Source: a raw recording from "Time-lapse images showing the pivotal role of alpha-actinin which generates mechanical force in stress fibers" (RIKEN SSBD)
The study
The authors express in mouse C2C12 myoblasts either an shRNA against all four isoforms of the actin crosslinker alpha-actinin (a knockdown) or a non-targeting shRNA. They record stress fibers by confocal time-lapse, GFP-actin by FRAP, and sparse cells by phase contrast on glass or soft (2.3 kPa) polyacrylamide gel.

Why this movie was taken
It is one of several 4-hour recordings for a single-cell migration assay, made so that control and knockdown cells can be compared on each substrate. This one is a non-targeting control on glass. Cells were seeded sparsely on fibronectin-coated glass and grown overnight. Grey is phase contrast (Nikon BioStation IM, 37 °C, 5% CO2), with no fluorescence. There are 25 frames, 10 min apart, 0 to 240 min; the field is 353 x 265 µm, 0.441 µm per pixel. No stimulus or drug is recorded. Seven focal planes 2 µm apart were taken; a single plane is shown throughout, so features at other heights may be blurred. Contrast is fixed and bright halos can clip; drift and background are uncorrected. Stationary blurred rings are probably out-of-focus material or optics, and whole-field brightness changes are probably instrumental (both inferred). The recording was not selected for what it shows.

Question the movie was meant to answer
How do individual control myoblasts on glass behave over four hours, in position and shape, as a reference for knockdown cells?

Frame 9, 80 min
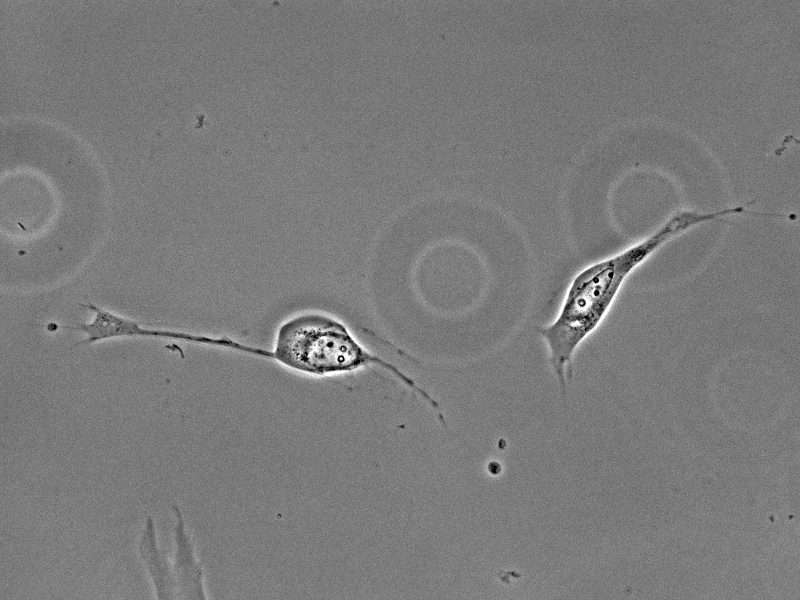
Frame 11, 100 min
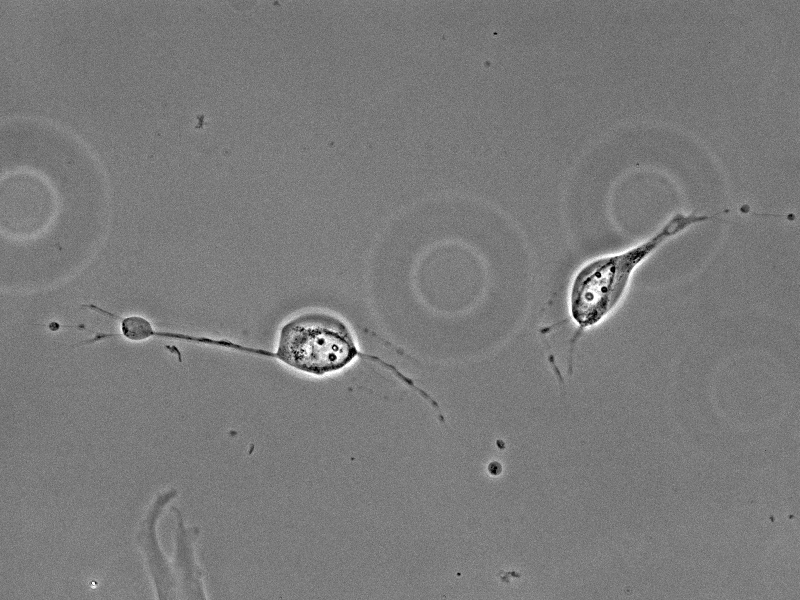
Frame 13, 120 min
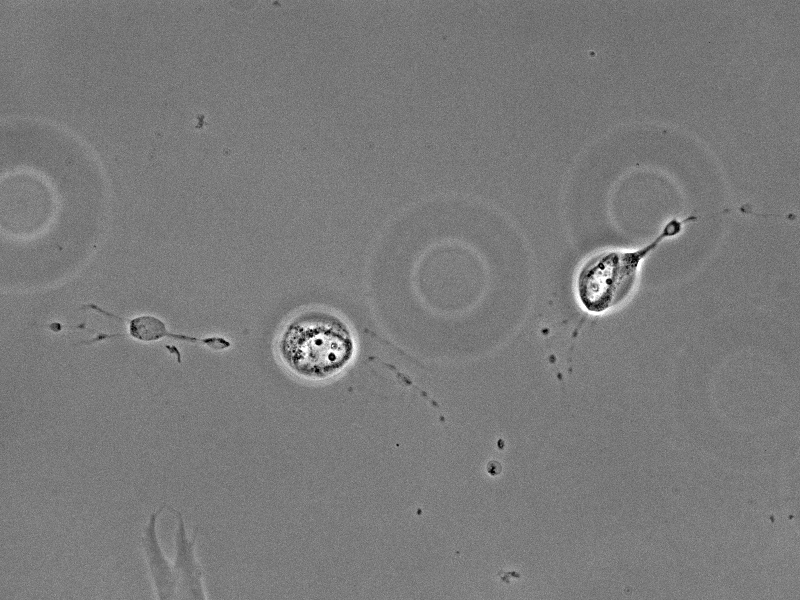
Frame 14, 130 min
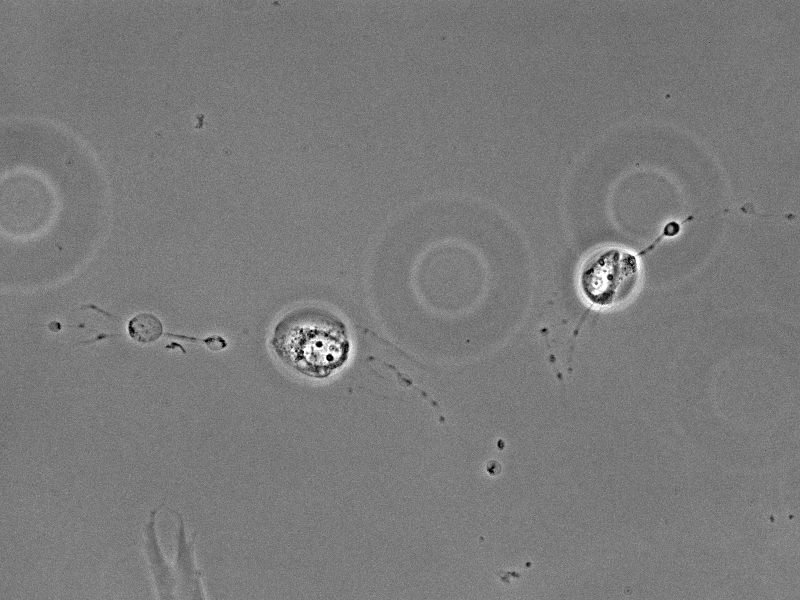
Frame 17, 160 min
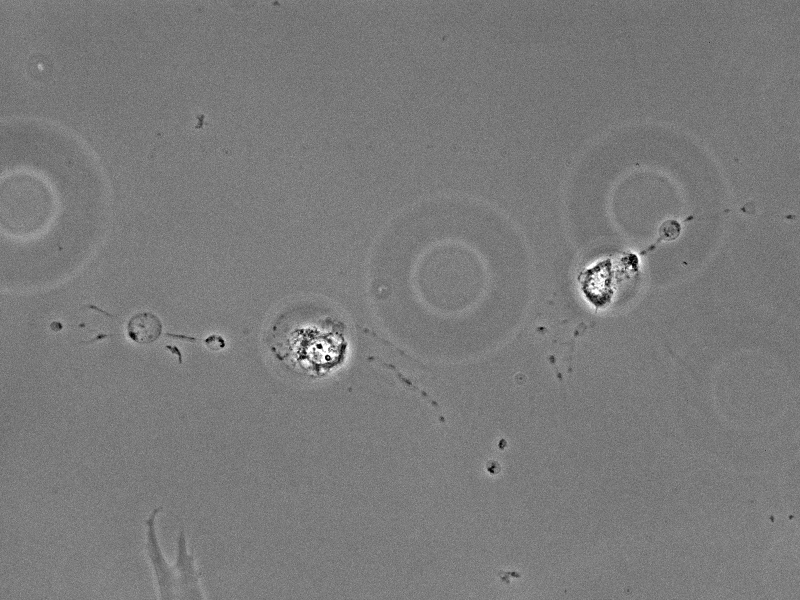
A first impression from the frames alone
Severed, nucleus-free fragments pale in step with their own parent cell, not with the time they were cut off. Seen: the bead beyond the left cell's short process loses its visible thread by about 70 min but stays dark until about 100 min. It greys at 110 min and by 120 min is a pale vesicle with a dark clump. The bead beyond the fork, roughly 120 µm from the body, greys at about the same time, the fork bulb pales at 120-130 min, and the left body pales at 130 min. The right cell's tail-tip bead pales around 130-140 min, its tail bulb by about 150 min and its body at about 140-160 min. Inference: severing does not immediately trigger leakage, since the first bead waited about 40 min. Loss of volume control seems grouped by parent cell, so each fragment may inherit its cell's membrane, energy or calcium state, or a cumulative damage dose, and run down without a nucleus. An invisible thread still joining bead to cell is the main alternative. The small dark particle beside the first bead does not pale, which argues against a focus change, though its identity is unknown.

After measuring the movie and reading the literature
Cell scraps do not pale by parent cell
Two cultured muscle-precursor cells died and left pieces of themselves behind; small pieces from both cells turned pale within the same quarter of an hour, while three pieces cut off in two other movies stayed dark for at least 90 minutes.

What is missing first: there is no permeability, calcium or caspase marker, only two dying cells, and one focal plane. Cause and mechanism are untested.

What is seen: in this control recording two of three myoblasts round up and die, and 7 of 7 measured remnants change from dark haloed droplets to pale vesicles with a dark clump. Calling this membrane leakage is an inference.

The grouping by parent cell fails. Three left beads reach half loss at 106, 118 and 122 min, two right beads at 112 and 114. Both right beads therefore pale with the other cell's beads and about 30 min before their own body (142 min). The first reader dated the right tip bead to 130-140 min; it is half clear at 100. Parent explains 12% of the spread (p 0.35). Bead versus bulb or body explains 60% (p 0.016), but the left bulb (118) precedes one bead, 15% onsets do not separate the classes, and a dark-area measure puts the right body level with its tip bead. Size order is a lead only.

That severing alone is not the trigger gains modest support. Three of three severed fragments in two other movies stayed dark for 90 min or more. One lost 16% of its signal, one is touched by its neighbour cell, one has its parent off field, and two come from knockdown cells. The first bead's 40-min wait is not shown: a faint line persists to 240 min in averaged frames, though single-frame tests are weak or empty.

Could the processing have produced it? No projection was used; averaging entered only the line test. The shown plane is fixed, and debris is constant, so a focus step is excluded, but tall bodies and low beads may read differently in one plane. The darkest bead sits at the black limit until about 100 min, so clipping could hide early paling and lengthen its apparent wait. Ten-minute sampling blurs differences of a frame.

Best reading: ordinary lytic death begun before break-up, with an external cause shared by both cells a live addition. The nearest paper opened, PMC12528690, already describes retraction remnants rounding into vesicles in apoptotic cells; only the timing comparison is left, in two cells. The likely source paper could not be opened.

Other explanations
1. Parent-cell clock (first reader): 2 of 2 right beads match the other cell's beads rather than their own body; R2 0.12, p 0.35. A parent effect on bulbs and bodies (left 118-132, right 142-146; 2 objects per cell) is not excluded. About 10%.
2. Common external timing (medium, light, temperature): fits the near-synchronous beads of both cells; the third cell at the lower edge keeps changing its protrusion to 240 min (supplied frames), so it would have to be selective. About 25%, and compatible with the best explanation as its trigger.
3. Fixed short delay after severing: fits 4 of 7 fragments (10-20 min); the fork bead (isolated from the bulb by 90, pale at 120-130) fits poorly, and 3 of 3 severed fragments in other movies did not pale in 90 min or more. Within the dying cells severing and death coincide, so it cannot be separated. About 10%.
4. Residual tether on the first bead: a faint line persists, also after bead and body have paled, so it may be an empty retraction fibre or track. Cannot tell.
5. Focus, plane choice or display: static debris rejects a focus step, but see full_report on clipping and the single plane.

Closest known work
Nearest opened: PMC12528690 (passages). Retracting apoptotic adherent cells, including MEFs on fibronectin, leave substrate-bound membrane tracks that round into about 2 um vesicles. Same: retraction remnants rounding into beads. Differs: vesicles there retain GFP (intact); the passages read do not time fragment lysis against body or parent. What is left as new is only that timing comparison, in 2 cells.
PMC6288192 (opened, passages): flow cytometry of apoptotic cells, apoptotic bodies and secondary necrosis; suspension cells, no per-fragment timing in the passages read.
Abstracts only: PMC4490561, beads-on-a-string fragmentation of apoptotic monocytes; PMC5216131 and PMC8720079, GSDME/DFNA5-driven secondary necrosis; PMC9786993, migrasomes that rupture or leak on retraction fibres of migrating cells.
No paper found that compares lysis times of detached fragments with parent and size; the search was brief and of abstracts.

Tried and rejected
First ROI positions for bodies and bulbs missed their targets, corrected in a check. First thread test found no line after 60 min but was contaminated by the bead's halo; replaced by a high-passed null comparison and a line-against-flank profile. Dark-area half-times are unreliable for bodies and the right bulb (160.7) because rounding-up changes the area; total contrast used instead, which still includes rounding in fixed boxes. Debris ROI in a check was misplaced; repeated in checks. Source paper not readable.

